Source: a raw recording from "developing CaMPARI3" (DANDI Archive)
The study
CaMPARI is a fluorescent calcium sensor that violet light converts permanently from green to red while calcium is high, marking active neurons. It also dims reversibly on binding calcium. The authors expressed CaMPARI1 and candidate variants in mice with viral vectors and compared them by two-photon imaging of living visual cortex.

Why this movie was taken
It is one of many recordings made to compare variants. Mouse phpV9-6 (P60, sex unknown) received CaMPARI1 variant 9 by retro-orbital injection of a PHP.N-capsid virus. Visual cortex, 90 µm deep by the recording's name, 950 nm excitation, during visual stimulation of unrecorded type and timing. Left: fluorescence (darker when calcium rises). Right: same area, fall below each pixel's 85th percentile in noise units, 1 black to 10 white. The clip runs 0 to 59.6 s, 150 frames 0.4 s apart, each averaging 12 raw frames (30 Hz). It is a 172x172 px crop of a 512x512 field, smoothed, scale unknown, placed to include the clearest local dip in the authors' traces, so not random. No motion or bleaching correction; noise mottle, movement, bleaching, stray light or vessel shadows can appear on the right.

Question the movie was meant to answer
Does this variant's fluorescence change during visual stimulation, and if so where and when?

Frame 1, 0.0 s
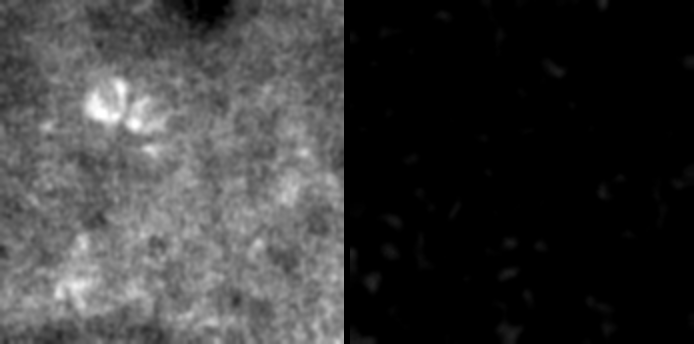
Shallow visual cortex is close to its bright baseline here, so there is no sign yet of a concerted calcium rise. At 90 µm this is probably deep layer 1 or the top of layer 2, where sparse cell bodies sit among dense dendrites and axons. Two adjoining cells, probably neurons, carry much of the sensor; the clearer one is a bright rim around a dimmer centre, as expected if CaMPARI fills the cytoplasm and is largely kept out of the nucleus. The grainy glow around them is probably neuropil too fine to resolve, and the dark gap at the tissue's upper edge is probably a blood vessel, or its shadow.

When a neuron fires, voltage-gated channels, and at synapses NMDA receptors, admit calcium. Calcium-bound calmodulin in the sensor then reversibly dims the green form, and fluorescence recovers as pumps and exchangers clear the calcium. The experiment asks whether visual drive causes such dips in this variant; permanent conversion to red is not read out here.

The fall map is almost empty, with only faint scattered specks and nothing outlining the two cells. That fits low resting calcium, although any later bleaching would also make this first frame look quiet.

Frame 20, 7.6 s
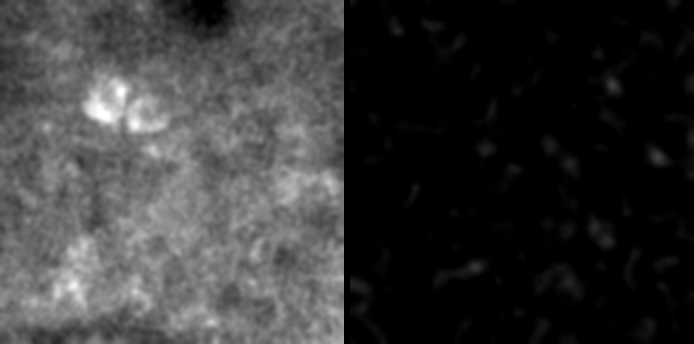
The tissue dims slightly and together over about two seconds, without a clear local calcium event. Fluorescence is highest at about 4 to 5 s, when the fall map is almost blank, then drops by nearly 2% of the raw signal by 7.2 s, in both cells as well as the neuropil. The faint specks that appear from about 6.4 s are scattered and trace no process, as expected when a small overall drop lifts noise above the map's threshold. They could be the start of a weak, shared calcium rise in many fine dendrites and axons, whose inputs often become active together in visual cortex. But a drop this even across somata and neuropil fits a slight focus or brightness change at least as well, and it is rather abrupt for bleaching alone.

Both cell bodies keep bright cytoplasm, and neither falls clearly more than its surroundings, so neither shows a calcium rise large enough for this variant to report. The second cell now also shows a bright rim around a dimmer centre, supporting sensor-filled cytoplasm around a nucleus in both. That clearer outline probably reflects less noise or a slight focus change, not activity.

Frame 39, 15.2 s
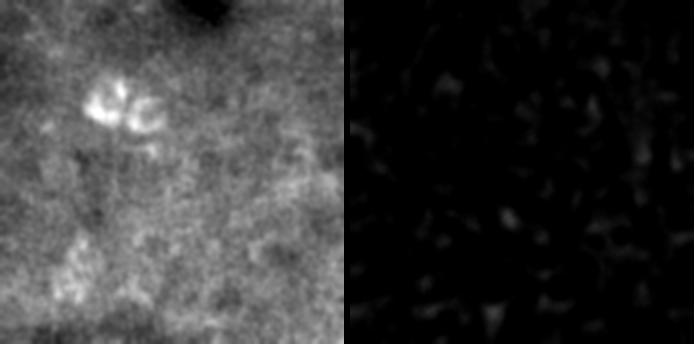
The neuropil has not built a sustained local calcium rise, which weakens my earlier suggestion that the specks at 7.6 s began a shared one. They thin out by 8.8 to 10.0 s, then return faintly in different places, while the tissue as a whole stays about 2% below its brightness at 4 to 5 s. Clearance after a brief calcium rise should have restored it, so slow bleaching, drift or a lasting focus change is likelier. A faint branching patch below the two cells at 12.8 s and a compact one in distant neuropil at 14.0 s are each largely gone in the next view. Calcium in a small dendritic segment could rise and clear within about a second, but neither patch matches a recognisable process, so noise is at least as likely.

Both cell bodies keep bright cytoplasmic rims. At 15.2 s a weak fall touches only the upper part of the first cell; spiking would be expected to raise calcium through most of the soma, so this is probably not a somatic response. Either these cells are firing little, or their calcium rises are too small for this variant to report.

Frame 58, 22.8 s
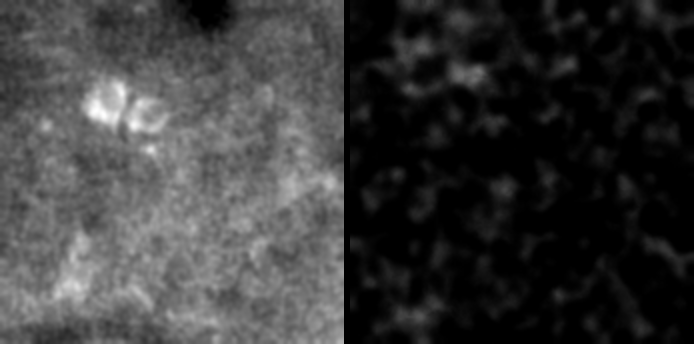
The tissue brightens and dims as a whole by about 1% in this interval, and the faint falls follow that rhythm rather than marking particular processes. They become more numerous by 17.6 to 19.2 s, thin out at 20.4 s as fluorescence briefly rises everywhere, and are the most extensive so far at 21.6 and 22.8 s, when it has fallen again in neuropil near and far from the cells. Visually driven input reaching many fine dendrites and axons together could dim the tissue in this diffuse way, but so could a slight change of focus or illumination. The partial recovery argues against bleaching alone, although each rise stops below the last and leaves a slow underlying loss.

The strongest fall at 22.8 s lies along the upper edge of the first cell and the neuropil just beyond it, while most of that cell's cytoplasmic rim stays bright. This neuropil does dim slightly more than the tissue on the opposite side of the cells, so weak local input is possible, but the one-sided fall is not what somatic calcium would be expected to give. The second cell also keeps its rim, so neither soma shows a convincing response yet.

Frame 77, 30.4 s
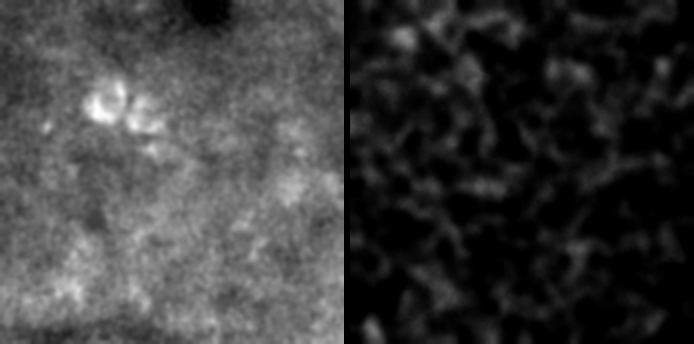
The neuropil has not sustained the weak shared calcium rise that the diffuse falls at 22.8 s might have begun. The falls thin out by about 24 s, return modestly near 26 s and fade again by 29.2 s, each time as fluorescence across the tissue drops and partly recovers by about 1%. At 30.4 s another such drop, complete in little more than a second, spreads a faint network of falls over most of the tissue, the widest so far. Many fine dendrites and axons receiving input together could dim the sensor this quickly. However, the network follows no recognisable process and its patches keep changing place, as noise would when a small overall drop lifts it into view. Beneath these swings the tissue is now about 4% dimmer than at 4 to 5 s, so slow bleaching or drift is probably lowering the baseline as well.

The first cell keeps its bright cytoplasmic rim. The second cell's rim looks patchier by 30.4 s, but the fall map shows only a weak streak near its border with the first cell, not a fall filling its soma. Neither cell yet shows a convincing somatic response.

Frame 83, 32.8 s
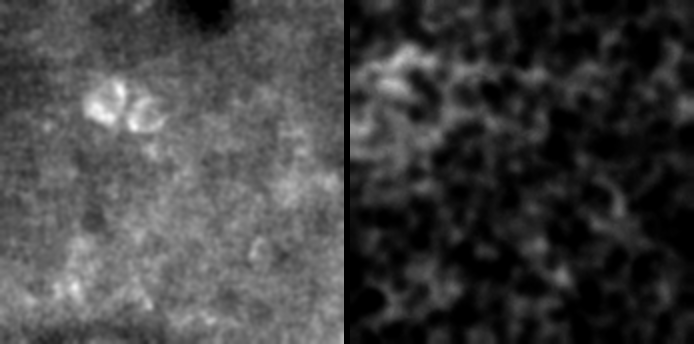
The neuropil beside the first cell, on the side away from the second, now dims in the first clear local event of the movie. After a lull at 31.6 s, its fluorescence falls by about 4 to 5% by 32.8 s, roughly ten times its usual fluctuation, while tissue far from the cells loses only about 1%. The dimmed region also widens toward the first cell over those 0.8 s, so it is spreading rather than flickering. A calcium rise in many fine processes, recruited one after another, could do this; so could something absorbing light as it moves above the tissue.

The first cell begins to take part. By 32.8 s its lower cytoplasm has dimmed beyond its ordinary variation, while its upper part has hardly changed, so the dimming may be reaching the cell from the neuropil beside it. A compact fall near the second cell at 32.0 s fades again and stays within that cell's usual variation.

Movement explains this poorly: the outlines of both cells stay in place, and a focus change should affect the whole plane together rather than one side. Whether the dimming persists, recovers or travels on will help separate the candidates.

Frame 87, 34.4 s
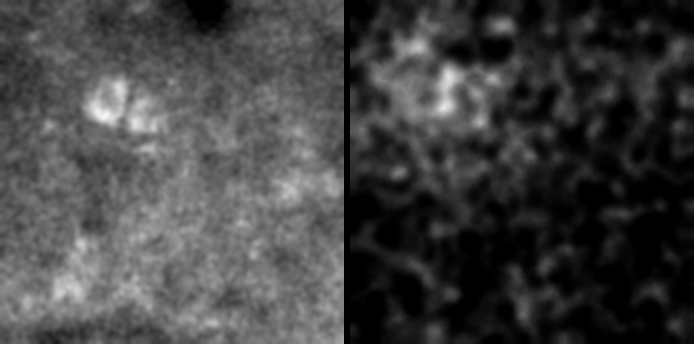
The first cell dims as the event beside it spreads across its soma, its best candidate yet for a calcium rise. Its cytoplasm falls gradually from 33.2 s and has lost about 4% by 34.4 s, in both its lower and upper parts, while the probable nucleus, where sensor is scarce, changes less. Repeated spikes could add calcium faster than pumps clear it and build such dimming over about a second. But the surrounding neuropil dims as well, and a passing shadow would also take more light from a bright soma than from dimmer tissue, so the cell's fall alone does not identify spiking.

The neuropil on the far side of this cell is at its dimmest at about 33.2 s and is starting to recover while the soma is still falling. The second cell has begun to dim by 34.4 s, and much of the distant tissue stays near its previous level. The dimming is therefore moving from the outer neuropil, through the first cell, toward the second. Bleaching cannot do this, and a shift of the whole focal plane should not arrive in turn. The cell outlines also stay in place, so sideways movement is an unlikely cause.

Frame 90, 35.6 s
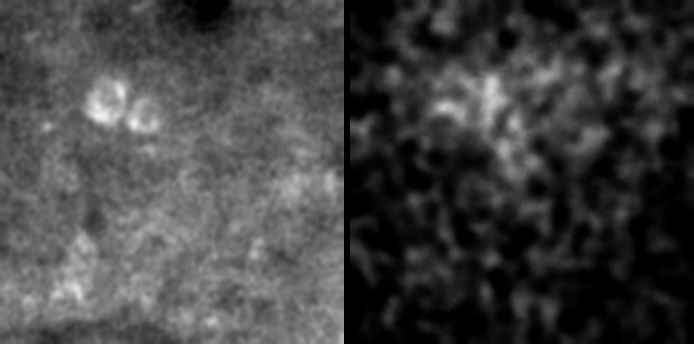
The dimming now covers both cells, with the second joining as the neuropil beside the first recovers. The first cell's cytoplasm is at its dimmest from 34.8 to 35.6 s, about 5% down. Its upper side and probable nucleus then begin to brighten while its lower side stays dim, leaving the arc of falls across the lower soma. The second cell's cytoplasm keeps dimming and reaches its lowest level, also about 5% down, by 35.6 s. These are the largest somatic changes so far, several times the usual variation of either cell.

Calcium passing from cell to cell, or reaching each in turn through shared processes, could produce this sequence, with pumps and exchangers restoring fluorescence behind it. Spikes confined to one neuron would not be expected to dim its neighbour and the intervening neuropil in order. A shadow sliding over the tissue would do so too.

Both cells also lose about a tenth of their contrast with their surroundings as they dim, so a rim that looks patchy here need not mean that the focus has moved. Neuropil beyond the second cell is beginning to fall as well, continuing in the same direction, while tissue farther from the vessel gap changes little.

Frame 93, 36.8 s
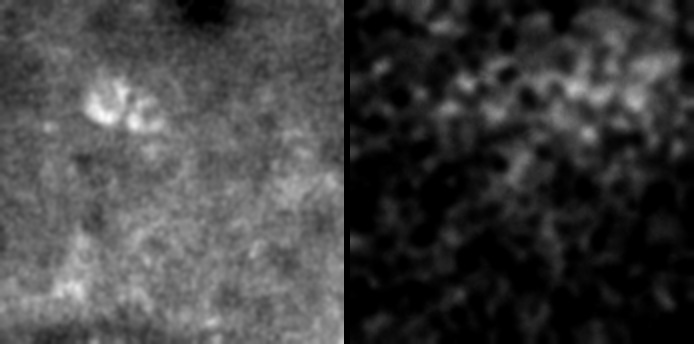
The neuropil beyond the second cell is now the main site of dimming, while both cells recover. The falls there join into a broad band by 36.0 to 36.4 s and persist at 36.8 s. The first cell's cytoplasm regains more than half of its loss by 36.8 s, and the second cell's, lowest at 35.6 to 36.0 s, follows; its centre stays dim slightly longer.

Since 32 s one patch of dimming has crossed the tissue almost steadily, deepest beside the first cell at about 33 s, in that cell at about 35 s, in the second just before 36 s and in the neuropil beyond it at about 36.5 to 37 s. Each place dims for roughly two and a half seconds, and the patch advances about 1.3 soma diameters per second. If the somata are 10 to 15 µm wide, that is roughly 13 to 20 µm/s. Neuronal waves in rat visual cortex travel near 100 mm/s [PMC3733618], whereas calcium waves in cultured astrocytes travel at 9 to 23 µm/s [PMC5640625]. A glial or other slow calcium wave would therefore fit the speed, if the sensor is in those cells, which the movie cannot show. A drifting light-absorbing shadow fits as well. Quiet tissue farther from the vessel gap argues against uniform bleaching or a whole-plane focus shift.

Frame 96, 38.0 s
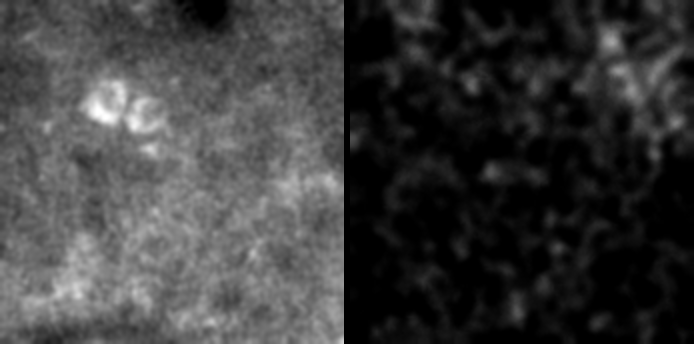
The travelling dimming leaves the two cells and fades in the neuropil beyond them. Both somata are back at or slightly above their earlier trend by 37.6 s. The neuropil beyond the second cell, lowest at about 36.4 to 37.2 s, has recovered about two thirds of its loss by 38.0 s. The broad band thins by 37.2 s and breaks up by 37.6 s, leaving weak falls mainly in the farthest neuropil. Calcium clearance from fine processes and somata could restore fluorescence over about a second in each place, and such recovery rules out bleaching as the main cause. A shadow that had moved on would leave the same pattern.

The rims of both cells look clear again because their cytoplasm has regained its brightness over the surroundings; the outlines have not moved. This supports a real passing loss of light from the cells more than a lasting change of optical plane. The recovery sweeps outward from the cells, in the same direction as the onset, so no part of the tissue behaves as though it were responding alone.

The remaining far falls include a narrow slanted streak that roughly holds its place from 37.2 s. It could be an active dendrite, but no matching process is visible.

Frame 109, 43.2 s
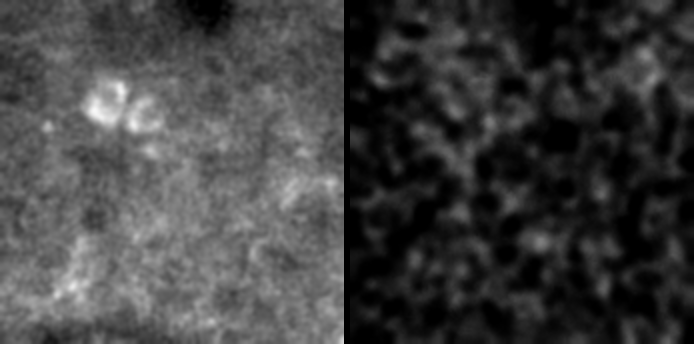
The neuropil completes its recovery by about 39.6 s, when the far falls and the slanted streak have mostly faded, so the dimming that began near 32 s was reversible. Fluorescence even rises about 1% above its declining trend at 39 to 40 s, in tissue the event did not cross as well as in tissue it did. It then drops by nearly 2% between 40 and 41.6 s, again across the whole tissue at once. Weak falls return by 40.8 s and form a mosaic over most of the tissue from 41.6 to 43.2 s.

This second drop has no starting point and no direction, unlike the earlier one. A weak calcium rise shared by many fine dendrites and axons, or a change of arousal acting through them, could dim the tissue together. A slight focus or illumination change would do the same and push noise above the map's threshold in a scattered way; bleaching would not normally be so abrupt.

The first cell's falls are local: on its lower soma at 40.8 s, along its upper edge at 41.6 and 42.4 s, then low again at 43.2 s. They stay near its ordinary variation, far below its dimming at 35 s, and the second cell changes little, so neither soma shows a convincing response.

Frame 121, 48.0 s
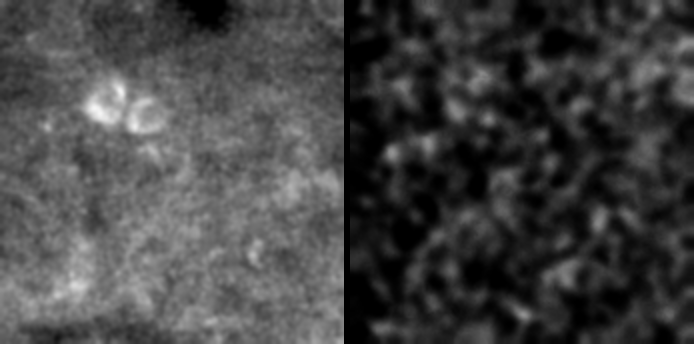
The neuropil no longer returns to its early brightness, yet nothing builds in one place as it did near 32 s. The weak mosaic thins by 44.0 s during a small overall brightening, then faint falls return in different places, including the neuropil beyond the second cell at 45.6 s, and are widespread again at 48.0 s. By then the tissue is at least 5% dimmer than at the start, as low overall as during the travelling event, because the loss is now spread everywhere. The loss is greatest in the neuropil beyond the second cell. A slow rise in background calcium could dim the sensor over tens of seconds, but bleaching or gradual drift of the focus would do so more simply, and an uneven loss fits drift particularly well.

The first cell shows small falls over its upper soma from 45.6 to 47.2 s, most compact at 46.4 s, yet its cytoplasm as a whole stays within its ordinary variation. Somatic spiking should dim the cytoplasm more broadly. By 48.0 s the second cell again shows a clear rim around a darker centre. Such changes in small structures are no larger than the fluctuations of the surrounding tissue, so they say little about focus or activity.

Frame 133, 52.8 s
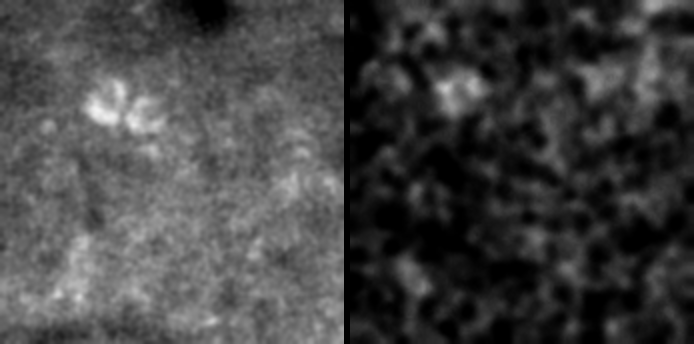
The first cell gives a compact fall in the map, but its actual dimming is too small to count as a convincing somatic calcium rise. Weak falls gather over its upper soma and the border with the second cell from 49.6 s, become diffuse by 51.2 s, then consolidate at 52.0 s into a patch about the size of the cell, which persists at 52.8 s. The cytoplasm as a whole is only about 1% below its declining trend, about a fifth of the fall it showed at 35 s and close to its ordinary variation. The map also counts the slow loss of the past minute, which makes a small change look more prominent now.

The fall sits toward the upper side of the soma, over part of the probable nucleus, while the lower cytoplasm stays bright. Spikes adding calcium faster than pumps remove it would be expected to dim the whole cytoplasm, so noise or slight movement is likelier. The second cell is, if anything, slightly brighter at this moment, so the two cells are not responding together.

Neuropil beyond the second cell also shows patchy falls at 52.8 s, without a recognisable process. This is where the slow loss has been greatest, so the patches need not be new activity.

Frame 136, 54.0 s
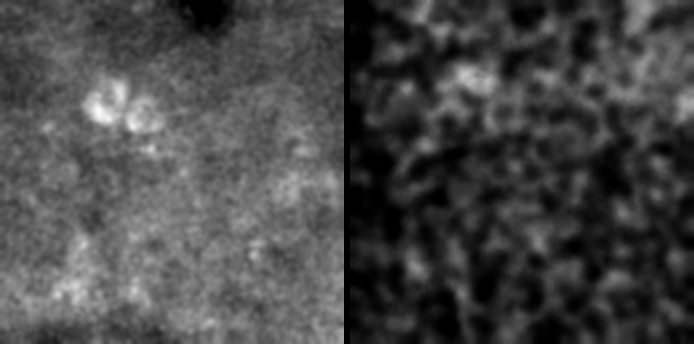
The tissue now dims as a whole again, by nearly 1% between 53.2 and 54.0 s, so the weak falls that spread across the neuropil do not mark a local event. The neuropil beyond the second cell loses its compact patches to a broader mosaic as this happens. Shared input to many fine processes could dim the tissue within a second, but the drop affects near and distant neuropil together, so a slight focus or brightness change fits at least as well.

The first cell's possible calcium rise breaks up. Its compact fall shrinks from 53.2 s and by 54.0 s is strongest at the cell's upper edge, toward the second cell and the neuropil just above. Its cytoplasm as a whole is no dimmer than the slow trend predicts, so there is no somatic calcium rise left to explain.

Weak falls partly encircle the second cell from 53.2 s and form a rough ring by 54.0 s, with the centre less affected. Cytoplasmic calcium dimming could produce this, but the ring is slightly displaced from the soma and the cell's own change is about 1%, close to its ordinary variation. It is probably part of the general drop.

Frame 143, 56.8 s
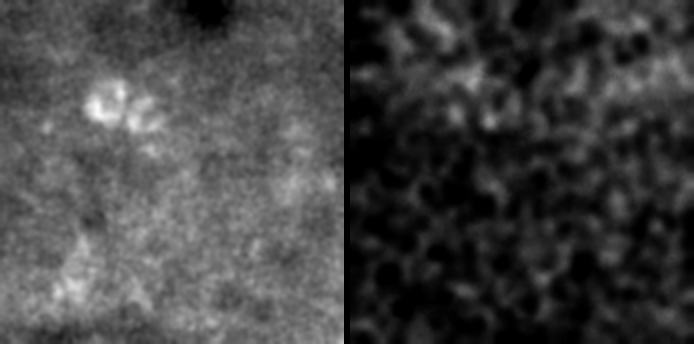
The tissue recovers from its brief overall dimming. Fluorescence is lowest at about 54.4 s, then rises by about 1% by 56.8 s in neuropil on all sides of the cells, which supports the whole-tissue drop I considered at 54.0 s. Calcium clearance from many processes at once could restore it, as could a return of focus or illumination. Weak falls persist mainly above the cells and in distant neuropil beyond the second cell, where the slow loss over the movie has been greatest; the tissue farther from the vessel gap has lost less and so looks recovered first. The faint slanted band there at 56.8 s traces no process. A compact fall farther below holds its place at 56.0 and 56.4 s, then fades; this could be a brief calcium rise in one small process, though noise is not excluded.

The second cell's rough ring of falls does not consolidate, leaving only small falls near its edge. The fall at the first cell's upper edge lingers through 56.0 s and weakens by 56.8 s, while its cytoplasm as a whole stays on or slightly above its slow trend. Neither soma therefore shows a calcium rise.

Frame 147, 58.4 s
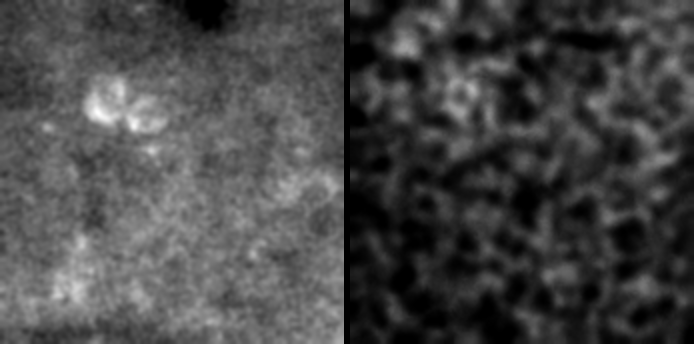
The first cell's falls take on a cell-like shape, but they probably do not mark a somatic calcium rise. They gather over its upper side and the border with the second cell by 57.6 s, then by 58.4 s form a weak ring around a less affected centre, closely matching the soma. Calcium rising in sensor-filled cytoplasm, with little sensor in the nucleus, would give this pattern. However, the cytoplasm is less than 1% below its slow trend, close to its ordinary variation and far short of the fall at 35 s. A small general drop would also draw such a ring, because cytoplasm bright with sensor loses more light than the dim nucleus.

Such a drop is present: the whole tissue dims by nearly 1% between 57.2 and 58.4 s, and faint falls spread across most of it as the distant slanted band breaks up. Diffuse input to many fine dendrites and axons is possible, but nothing starts in one place or travels. The second cell's rim looks complete again and its cytoplasm hardly changes, so the neighbours do not dim together as they did during the travelling event.

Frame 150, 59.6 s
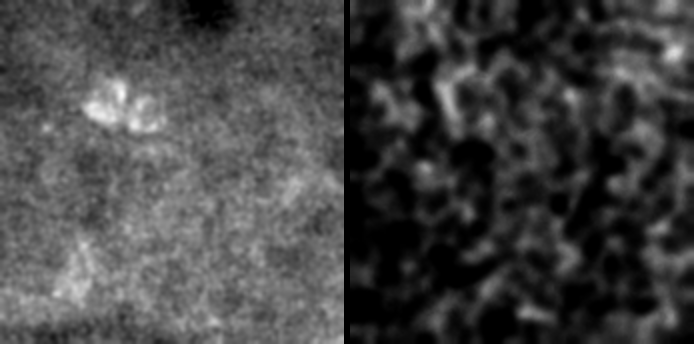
The first cell's possible calcium rise does not develop into a somatic response. Its ring of falls persists at 58.8 s, opens by 59.2 s and narrows by 59.6 s to a slanted streak along the upper cytoplasm facing away from the second cell. Its cytoplasm as a whole brightens slightly over the same second, along with most of the tissue, so calcium is not accumulating in this soma. Falls look stronger in neuropil beyond the second cell at 59.6 s, including a compact spot. Local input is possible, but the last view is noisier than those before it and this region has lost most light over the minute.

Across the minute, one event stands out: a reversible patch of dimming that crossed the tissue from about 32 to 38 s, passing from neuropil through the first cell and then the second to neuropil beyond. Its order and slow pace exclude bleaching and fit poorly with a jolt or focus shift of the whole plane. A slow calcium wave and a passing shadow both remain possible, and without stimulus timing it cannot be tied to vision. Otherwise the tissue lost at least 5% of its fluorescence slowly and unevenly, with small swings shared by the whole view.

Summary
Two adjoining cells, probably neurons, carry the sensor in bright cytoplasm around dim centres, probably nuclei, amid unresolved neuropil. When neurons fire or receive input, calcium entering through channels binds the sensor and dims it; pumps and exchangers then restore fluorescence.

The tissue was brightest at 4 to 5 s. It then lost fluorescence slowly, at least 5% by the end, with swings of 1 to 2% shared by the whole view; the shifting specks in the fall map mostly followed these. The main event came between. From 32 s a patch of dimming of about 5% entered beside the first cell and was deepest there at about 33 s. It crossed the first cell at about 35 s and the second just before 36 s, and reached neuropil beyond them at about 37 s, weaker by then. Each place dimmed for about two and a half seconds and recovered. All had largely recovered by 39.6 s. Later compact falls over the first cell, at 52.8 and 58.4 s, were close to its ordinary variation.

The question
The movie answers this partly. Fluorescence did fall and recover locally, once, between about 32 and 38 s, in neuropil and in both somata in turn. Whether calcium caused it is unresolved: a slow calcium wave and a shadow drifting over the tissue would look alike here. Bleaching cannot explain it, and sideways movement or a whole-plane focus shift fits poorly because the cells stayed in place and the dimming arrived in sequence. Neither soma gave an independent response that would suggest its own spiking. No change can be tied to vision without stimulus timing, and quiet somata do not show that this variant fails, since the cells may simply not have responded.

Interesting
1. The dimming advanced about 1.3 soma diameters per second, perhaps 13 to 20 µm/s if the somata are 10 to 15 µm wide. Neuronal waves in rat visual cortex travel near 100 mm/s [PMC3733618], but calcium waves in cultured astrocytes travel at 9 to 23 µm/s [PMC5640625]. Aberrant calcium microwaves at 5 to 25 µm/s followed viral sensor expression in hippocampus, though not in neocortex [PMC11265795]. Confidence is high that the patch travelled and reversed, low on its cause. Record a calcium-insensitive fluorophore and labelled vessels alongside: a shadow would dim both colours, calcium only the sensor.

2. The whole tissue dimmed or brightened by 1 to 2% within one or two seconds, notably at 5 to 7, 40 to 41.6 and 53 to 57 s. Brain movement in depth, laser fluctuation or arousal-related input could do this. The swings are clear, the cause a guess. Film the animal, record laser power and image several depths.

3. The slow loss was uneven, about 8% beyond the second cell but about half that in the tissue farthest from it, below the first cell. Drift of the focal plane fits this better than even bleaching, and raised background calcium is possible. I am confident of the trend, not its source. Compare longer recordings in darkness at several laser powers, then silence activity with tetrodotoxin.

